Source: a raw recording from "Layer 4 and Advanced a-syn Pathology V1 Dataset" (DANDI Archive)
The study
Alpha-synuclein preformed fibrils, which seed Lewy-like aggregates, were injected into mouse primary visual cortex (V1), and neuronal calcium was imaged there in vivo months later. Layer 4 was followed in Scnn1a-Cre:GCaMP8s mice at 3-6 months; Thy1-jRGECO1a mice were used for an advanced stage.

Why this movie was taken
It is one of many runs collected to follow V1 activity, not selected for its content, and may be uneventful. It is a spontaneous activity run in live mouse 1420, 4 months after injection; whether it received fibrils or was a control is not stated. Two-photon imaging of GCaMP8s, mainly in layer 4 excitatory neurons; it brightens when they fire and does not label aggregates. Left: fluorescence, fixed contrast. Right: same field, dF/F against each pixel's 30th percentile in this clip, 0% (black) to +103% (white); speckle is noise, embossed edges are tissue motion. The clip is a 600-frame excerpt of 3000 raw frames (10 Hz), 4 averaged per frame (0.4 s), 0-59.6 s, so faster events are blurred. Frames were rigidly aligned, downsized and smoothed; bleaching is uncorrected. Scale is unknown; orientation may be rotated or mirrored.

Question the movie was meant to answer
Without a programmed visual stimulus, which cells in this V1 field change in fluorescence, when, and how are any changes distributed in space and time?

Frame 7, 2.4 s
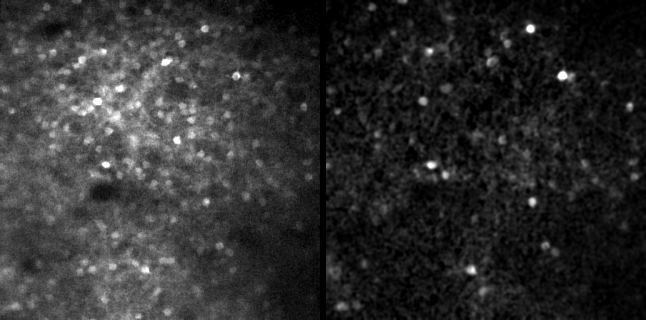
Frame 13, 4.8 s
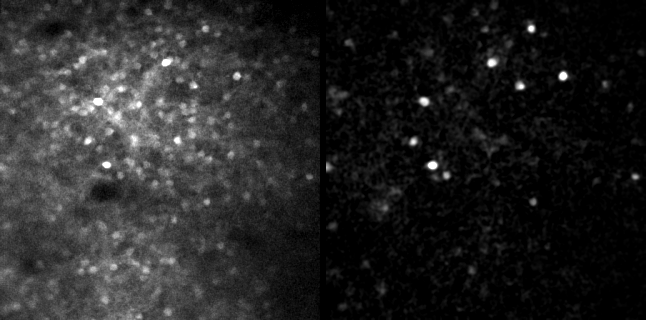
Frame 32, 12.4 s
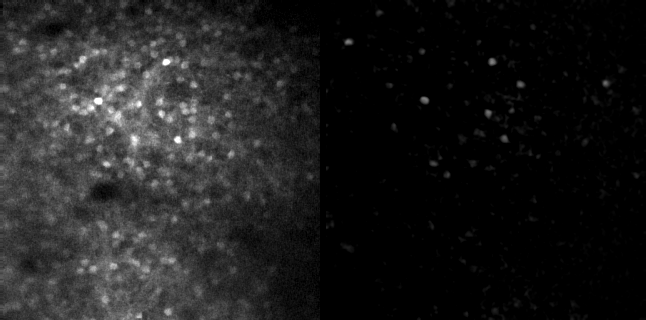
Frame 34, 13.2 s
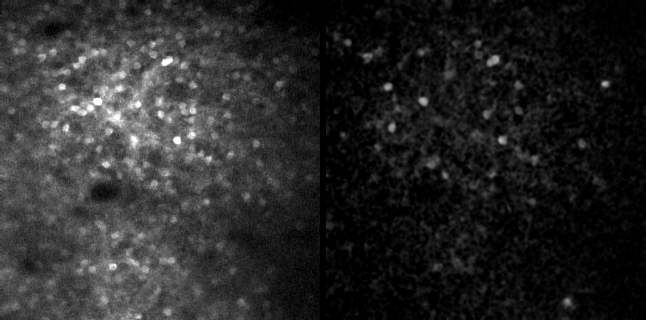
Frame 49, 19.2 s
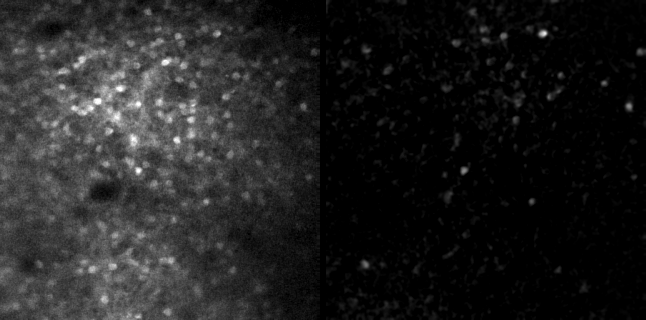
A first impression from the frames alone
A recurring neuron pair with interchangeable partners. Seen in frames: by position, the pair at about 20-30 s seems to be the same two somata that brighten at 44.8-45.2 s. One of them is alone and intense at 47.6-49.2 s, and the other dominates from 52.4 s. The cluster-side third cell of 25.6 s sits where the long-active upper cell was at 2-12 s, when the pair was not prominent, and a cell at that site is bright at 36.4 s, again without the pair. The trio at 57.6 s appears to have a different third cell, slightly to the outer side. Inference: these neurons may enter several short-lived ensembles, with leadership inside the pair changing, rather than forming one fixed group. Established knowledge: recurrent excitation and shared thalamic input could both produce this. It matters because field-average correlations near zero can hide a few recurring pairs.

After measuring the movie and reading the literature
Neighbouring neurons flicker together, then go separate ways
In one minute of a mouse visual cortex recording, two neighbouring cells lit up together clearly twice (and once more weakly, during movement) but also separately, and in a second run of the same field only one of them lit up, so a lasting pair is not shown.

First, the tests that came out against the claim or could not be run. The A-B pairing fails selection-corrected tests, is not seen in the one other run of the same field, and rests on two clear events. Spike inference on unaveraged frames was not possible.

The first reader saw neighbouring neurons brighten together, separately, and beside different third cells, and suggested short-lived ensembles with changing leaders. The description holds. The same somata are re-used: centroids of A and B stay within about a pixel, and the third cell is one site at 2-12 s, 21-27 s and 36.4 s. A and B rise together at 19-20 s and 24-26 s. B is then alone at 47-49 s and A dominates from 52.4 s. The third cell at 57.6 s is a different soma. A valley between A and B, and their solo events, argue against scattered light. A third joint rise, at 45 s, coincides with poor focus.

Is the pair special? Weakly. Its rise correlation (0.48) ranks 120th of 8,385 pairs; corrected for choosing among close neighbours, p is 0.16. Leaving out the two main joint rises reduces it to 0.07. In its favour, it is the best of 61 close pairs and strengthens to 0.63-0.68 without poor-focus frames. Both cells have better-matched partners elsewhere. 'Leadership' is only relative brightness: rises peak at zero lag.

In another run of the same field, A fires and B stays silent, although a small focus change could have hidden B. A third neighbour, T, follows A in both runs (0.75 and 0.68; corrected for A with any cell p 0.008 and 0.006, but not significant field-wide). T was picked after seeing the data. Co-activity among the 26 cells active in both runs is modestly preserved, even without A and T and after removing distance (partial rho 0.26). Some persistent structure is therefore present, but it does not single out A-B.

The best explanation is ordinary sparse spontaneous activity with partly shared drive. Co-rising pairs exceed independently shifted data in four of five movies, surviving motion regression; rec_16239222 does not show it. What drives it is untested: recurrent excitation, thalamic input and behavioural state cannot be separated at 0.4 s, and averaging could make staggered firing look simultaneous. No link to alpha-synuclein can be drawn, because the injection group is unknown.

No source paper was found. Stable, transient and shared ensemble membership in mouse V1 is already reported in layer 2/3 (PMC8376248). This adds one layer 4 example.

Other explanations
1. Genuine small ensembles in which A and B are flexible members (the reader's view), about 25%. It overlaps with the best explanation; the difference is whether specific membership is real. For: A-T rise correlation is 0.75 and 0.68 in two runs, corrected for A with any cell p = 0.008 and 0.006 (field-wide p 0.44 and 0.37, not significant); co-activity structure of the 26 cells active in both runs is preserved (partial rho 0.28 after removing distance, 0.26 without A and T, 0 of 1,000 permutations). Against: that supports A-T, not A-B; C-pair overlap follows no repeatable rule; D joins once.

2. Scattered light or neuropil making the A-B pair, about 2%. Against: valley and solo events. For A-T it is less firmly excluded: the mid-point correlation with A is 0.50 in the main run but -0.13 in rec_16239230.

3. Motion or axial shift producing the pairing, about 3% overall, plausible for 45 s alone. Against: correlation rises without those frames.

4. Axial shift between runs hiding B in rec_16239230: cannot be excluded. B patch r 0.82, baseline contrast 56 to 20 units; A's contrast fell more (32 to 5) and its events were still seen.

5. Alpha-synuclein effect: untestable, injection group not stated.

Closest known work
Nearest, PMC8376248 (passages read). Same: spontaneous two-photon activity in mouse V1 forms ensembles; some stable, others transient (one session only); under 20% of neurons belong to more than one stable ensemble ('shared'). Differs: layer 2/3, awake, long multi-session recordings with formal ensemble detection, no fibrils; here layer 4, about one minute per run, hand-picked cells. Left as new: only the layer and one example.

PMC8643497 (passages read). Same: fibril model, two-photon imaging, pairwise correlations compared with circularly shifted data. Differs: somatosensory cortex, layer 2/3, 9 months; correlation raised only during whisking; no recurring pairs in the passages read.

PMC4338011 (abstract only): pairwise spontaneous correlations in V1 rise under isoflurane; relevant because anaesthetic state is not stated here.

PMC9197391 (abstract only): defines ensembles as coactive groups in spontaneous and evoked activity; made in slices.

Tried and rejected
- Could not be run: spike inference on 3000 unaveraged frames, running/pupil state, injection group. rec_16238985 was not opened.
- Event-onset coincidence counting found no pair with 3 or more coincidences in the main run (null maximum about 1.9 on average), but the detector missed several A and B rises, so it is not a negative result.
- My earlier statement that the excess of co-rising pairs is not concentrated in close pairs holds for the main run only; close pairs are enriched in two other movies.
- C pair correlations (near zero) come from an edge site of a saturated cell and are weak evidence; C's timing comes from the right panel.
- Leadership: rise cross-correlation is symmetric at zero lag (0.38 / 0.48 / 0.37), so no leader can be named at 0.4 s.
- Ring control for A-T crosstalk was not clean, because the ring crosses real cells.
- Registration with rec_16239222 failed (correlation 0.02).
- Could processing have produced it? Averaging four frames hides order within 0.4 s and can make staggered firing look simultaneous; the 20% excerpt limits the count to 2-3 joint events; the 30th-percentile baseline does not create separate somata. The fluorescence panel shows the same events.

